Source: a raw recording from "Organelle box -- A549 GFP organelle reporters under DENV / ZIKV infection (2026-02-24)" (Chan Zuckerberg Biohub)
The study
Live A549 human lung adenocarcinoma cells, each well carrying one GFP-tagged organelle marker (MAP4, TOMM70, VPS35, ATG101, RAB11A or PEX3), were imaged in 3D every 6 h on a spinning-disk confocal, as two uninfected wells, a dengue-virus well and a Zika-virus well. The collection gathers comparable organelle time courses across these conditions.

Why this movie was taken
It is one field of the Zika well D4 (9 fields; they may overlap and are not independent replicates). Left: GFP-ATG101, a marker for autophagosome formation sites, as a maximum projection that may not span the full cell depth, gamma 0.7, fixed contrast; the brightest parts can saturate. Right: label-free phase reconstructed from brightfield, one plane. Scale 0.352 µm per pixel. Four frames, at 0, 6, 12 and 18 h after the first; filming began a few hours after virus addition, exact delay and dose not given. No channel shows which cells are infected. Cells can move, divide or detach unseen between frames. No correction for bleaching, drift or focus. The field was not chosen for what it shows.

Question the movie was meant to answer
Over 18 h in a Zika-exposed well, do the ATG101 signal, its distribution, or the cells' number and shape change, and if so, how?

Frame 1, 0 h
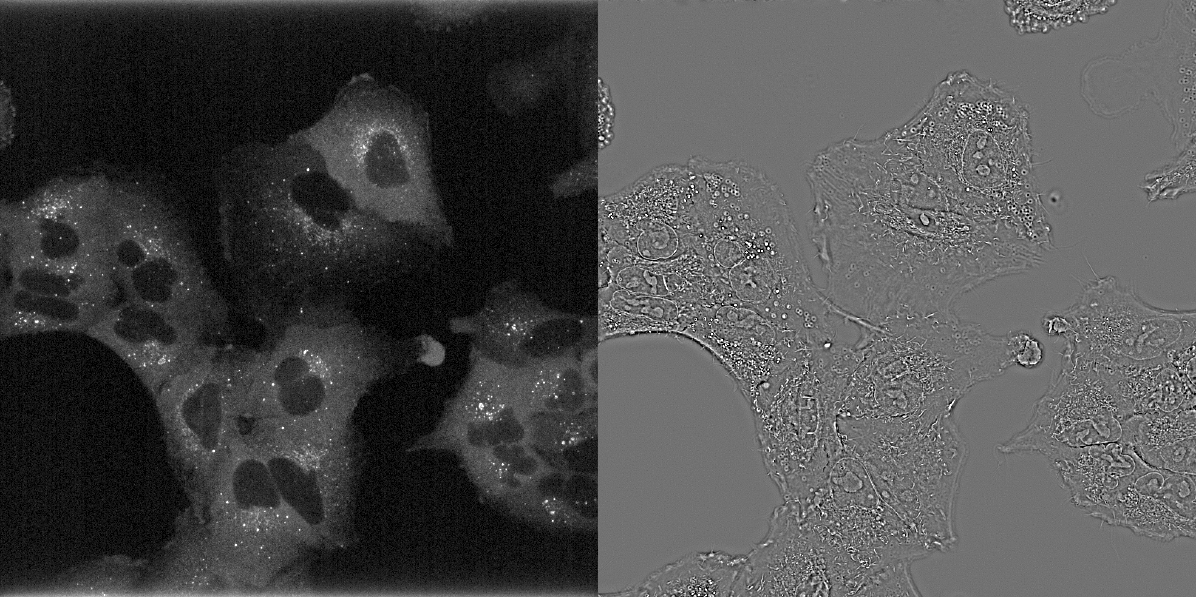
These A549 epithelial cells carry GFP-tagged ATG101, a subunit of the ULK1 initiation complex with ULK1, ATG13 and FIP200. In other cells, ATG101 pairs with and stabilises ATG13. When starvation or stress relieves mTORC1 inhibition, the complex gathers on ER-associated membrane and starts a phagophore, so a cytosolic pool condenses into puncta that normally last only minutes. Zika virus builds its replication compartments from ER, and in other cell types it both induces autophagy and blocks ER-phagy by cleaving the receptor FAM134B (PMC6971992). The experiment asks whether this shifts ATG101 or damages the cells.

At this first time point, already some hours after virus addition, most cells look healthy: flat, spread, joined in islands with free lamellar edges. Two cells cut by the field's edges are instead fringed with small round blebs, a sign of stress or incomplete spreading; uninfected wells contain similar cells. Most ATG101 is diffuse in the cytoplasm and scarce in the nuclei, with puncta concentrated beside many nuclei, probably in the ER- and Golgi-rich region. This fits basal initiation, though some bright spots could be aggregates or lysosomal material. Of the two touching cells above the central island, one holds about three times more cytosolic ATG101, probably from higher expression and greater thickness, yet both carry a dense perinuclear field of fine puncta. A rounded, ATG101-containing knob caps one cell's process, perhaps a bleb or a retracting tip. Nothing here identifies infected cells.

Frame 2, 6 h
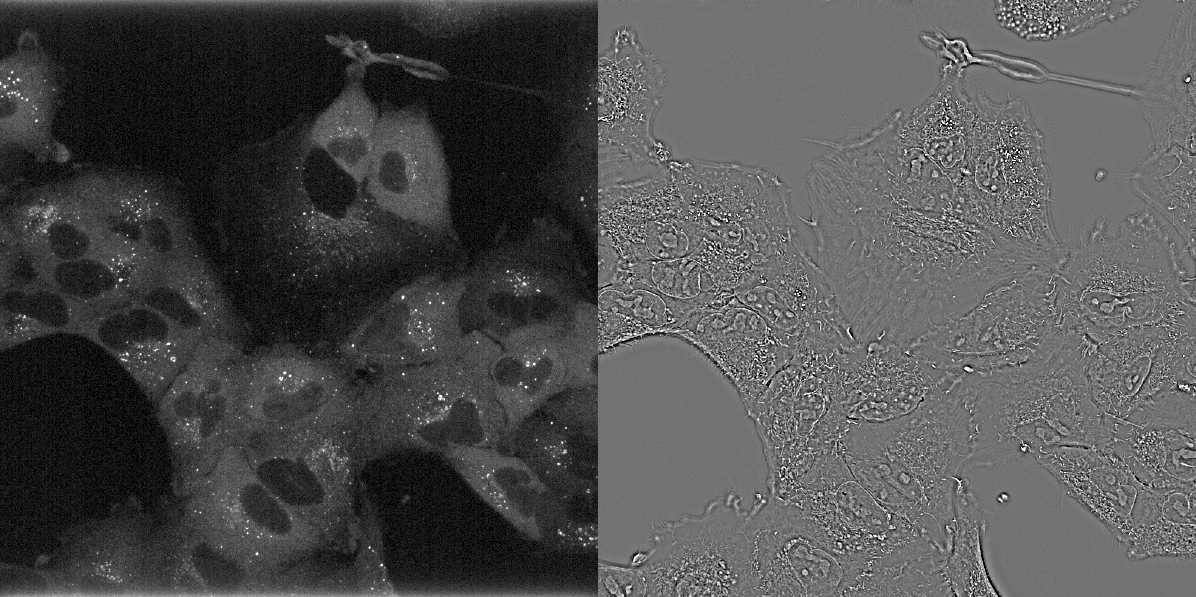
The cells are still behaving as a motile, growing epithelium: the central and right-hand islands have spread into the gap between them and now meet in a nearly continuous sheet. The knobbed process that reached into that gap is gone, so it was more likely a transient protrusion or retracting tip than a sign of a dying cell.

The strongly expressing cell above the islands has apparently divided, because two smaller cells with similar cytosolic ATG101 now sit in its place, though mitosis itself fell between frames. The pair shows fewer puncta than the earlier cell, while their large, dim neighbour keeps its fine perinuclear field. One of the pair is joined to a long, thin, ATG101-containing strand, perhaps a stretched tail left by migration.

Elsewhere ATG101 remains mostly cytosolic with juxtanuclear clusters, some coarse, as before. That suggests continuing autophagosome initiation without a field-wide surge, although snapshots 6 h apart cannot measure flux. No widespread rounding or detachment indicates virus-induced damage yet.

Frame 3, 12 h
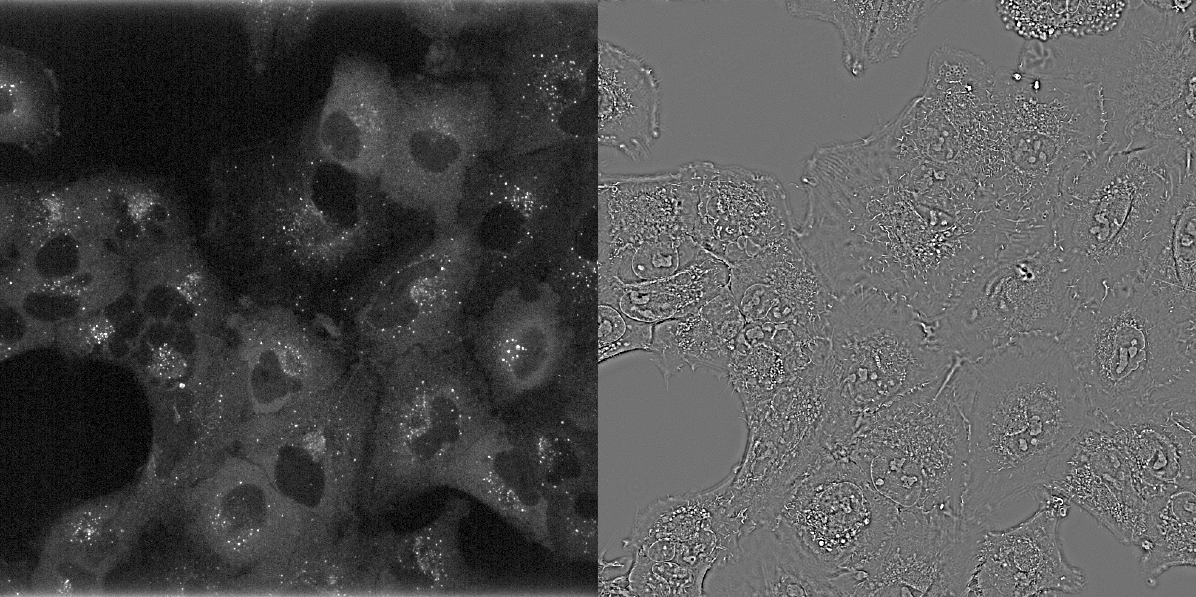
The epithelium keeps closing its gaps. Cells have spread or moved into the space between the two apparent daughters and their right-hand neighbours, joining them into an almost continuous sheet. The daughters have flattened. In the daughter next to those neighbours cytosolic ATG101 has dimmed by about a quarter, in its sister only slightly; because bleaching should hit both alike, thinner cytoplasm is the likelier reason, although reduced expression could contribute. Their long strand is gone, either retracted or detached.

ATG101 still forms puncta beside most nuclei. In the spindle-shaped cell below the daughters, the scattered coarse spots of 6 h have given way to a compact juxtanuclear patch of fine puncta over a brighter haze; the daughters show fainter patches. Such clustering could mean initiation on ER near the Golgi and centrosome, or virus-remodelled ER. Similar patches existed earlier in the left island and also occur in uninfected wells, so they do not identify infection.

One lower-central cell is packed with coarse perinuclear granules in phase, perhaps vacuoles or lipid droplets, but it remains attached. Widespread cell damage is still absent.

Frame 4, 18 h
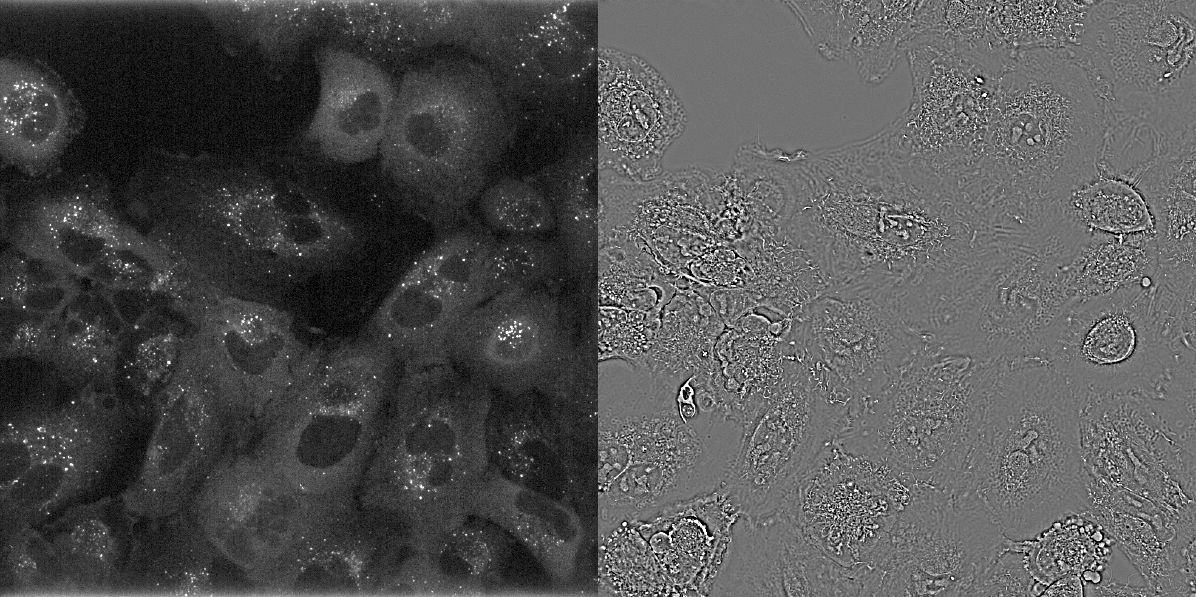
The epithelium keeps spreading, while a few cells look compact, blebbed or crowded. A large, flat, punctate cell now occupies most of the left-hand gap, with a small refractile body, perhaps a cell remnant, beside it. The neighbouring island has piled up, with crescent-shaped clear spaces in or between its cells. On the right, one formerly flat cell has a compact, sharply outlined body in phase, though a skirt of ATG101-containing cytoplasm still surrounds it and its puncta, clustered before, now lie over the nuclear region. Above it two cells stand where one flat cell was: one compact and sharply outlined, with dispersed puncta, the other flatter. Contraction, division or immigration could each explain this pair. A lower-right cell is fringed with large blebs or vacuoles. In contrast, the blebbed cell at the upper edge has lost its fringe, or been replaced by flatter cells, so blebbing need not precede death.

ATG101 remains mostly cytosolic and puncta per cell area have hardly changed, but the brightest puncta have become denser, suggesting more or longer-lived initiation sites, or aggregates. The spindle-shaped cell's compact patch has opened into scattered puncta around its nuclear region, so that arrangement was reversible. In a central cell, coarse puncta fill a rounded zone indenting the nucleus. Zika replication compartments form beside the nucleus around the centrosome and recruit Golgi (PMC13517270), but this nucleus was already lobed, with puncta at its cleft, at 0 h, and lobed nuclei beside puncta are common in uninfected wells. Compact and blebbed cells occur there too, so nothing here can be assigned to Zika.

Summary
ATG101 works in the ULK1 complex, which in other cells gathers on ER-associated membrane to start phagophores. Here most of it stays in the cytosol throughout, with puncta concentrated beside nuclei, consistent with continuing basal initiation, although aggregates are possible.

At 0 h most A549 cells form healthy-looking islands with free lamellar edges, but two cells at the field's edges are fringed with blebs. By 6 h the central and right-hand islands have met, and one strongly expressing cell has apparently divided. By 12 h the two daughters have flattened and joined their neighbours, and compact juxtanuclear patches of fine puncta are evident in several cells. By 18 h a large flat cell occupies most of the left-hand gap, bright coarse puncta are denser, and the spindle-shaped cell's patch has dispersed. Two right-hand cells now look compact, a lower-right cell is blebbed and the left island is piled up. Spreading, migration and probably division therefore dominate; signs of stress stay local.

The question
The movie answers partly: it describes change but not its cause. ATG101 shows no field-wide surge or loss: mean signal over cells falls by under a tenth and puncta per cell area stay level. Its distribution varies from cell to cell, with compact patches at 12 h. The brightest puncta rise from about 6% to 10% of all puncta by 18 h. That share fell in three uninfected fields and rose in only one of two other Zika fields, so it is a lead, not a virus effect. Cells cover about 57% of the field at 0 h and 89% at 18 h, and more of them are present, through apparent division and probably immigration; lobed nuclei prevent an exact count. Shape changes mainly by spreading, with compaction of a few cells at 18 h and blebbing in a few cells both early and late. There is no widespread detachment. Compact and blebbed cells also occur in uninfected wells. In A549 cells given another Zika stock, impedance began to fall, with rounding, only about 24 h after infection (PMC9431523), so little damage here does not exclude infection, which needs a marker.

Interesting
1. The strongly expressing cell has a dense ring of fine puncta at 0 h, as many as its dim neighbour despite threefold more cytosolic ATG101. Its apparent daughters lack that ring at 6 h at similar cytosolic level, while the neighbour keeps its field. Cell division, during which autophagy initiation is repressed in other cells (PMC7138195), may have reset the sites; this is a guess, since mitosis was not seen and haze can hide puncta. Minute-scale imaging through mitosis with endogenously tagged ATG101 and WIPI2 would test it.

2. A central cell's nucleus is lobed, with puncta beside its cleft, from 0 h, and at 18 h coarse puncta fill a rounded zone there. This long-lived arrangement is more likely an ordinary Golgi-centrosome region; a Zika replication zone is possible but weakly supported. Zika compartments themselves gather around the centrosome and recruit Golgi (PMC13517270), so GM130 and pericentrin alone would not separate them; dsRNA or NS4B staining in infected and uninfected wells would.

3. The spindle-shaped cell's puncta go from scattered to compact to scattered (6, 12, 18 h). This may reflect microtubule-based transport or changing initiation sites. The rearrangement is fairly certain, the mechanism unknown. Minute-scale imaging with LC3 and a microtubule marker, with and without nocodazole or bafilomycin, would distinguish movement from turnover.

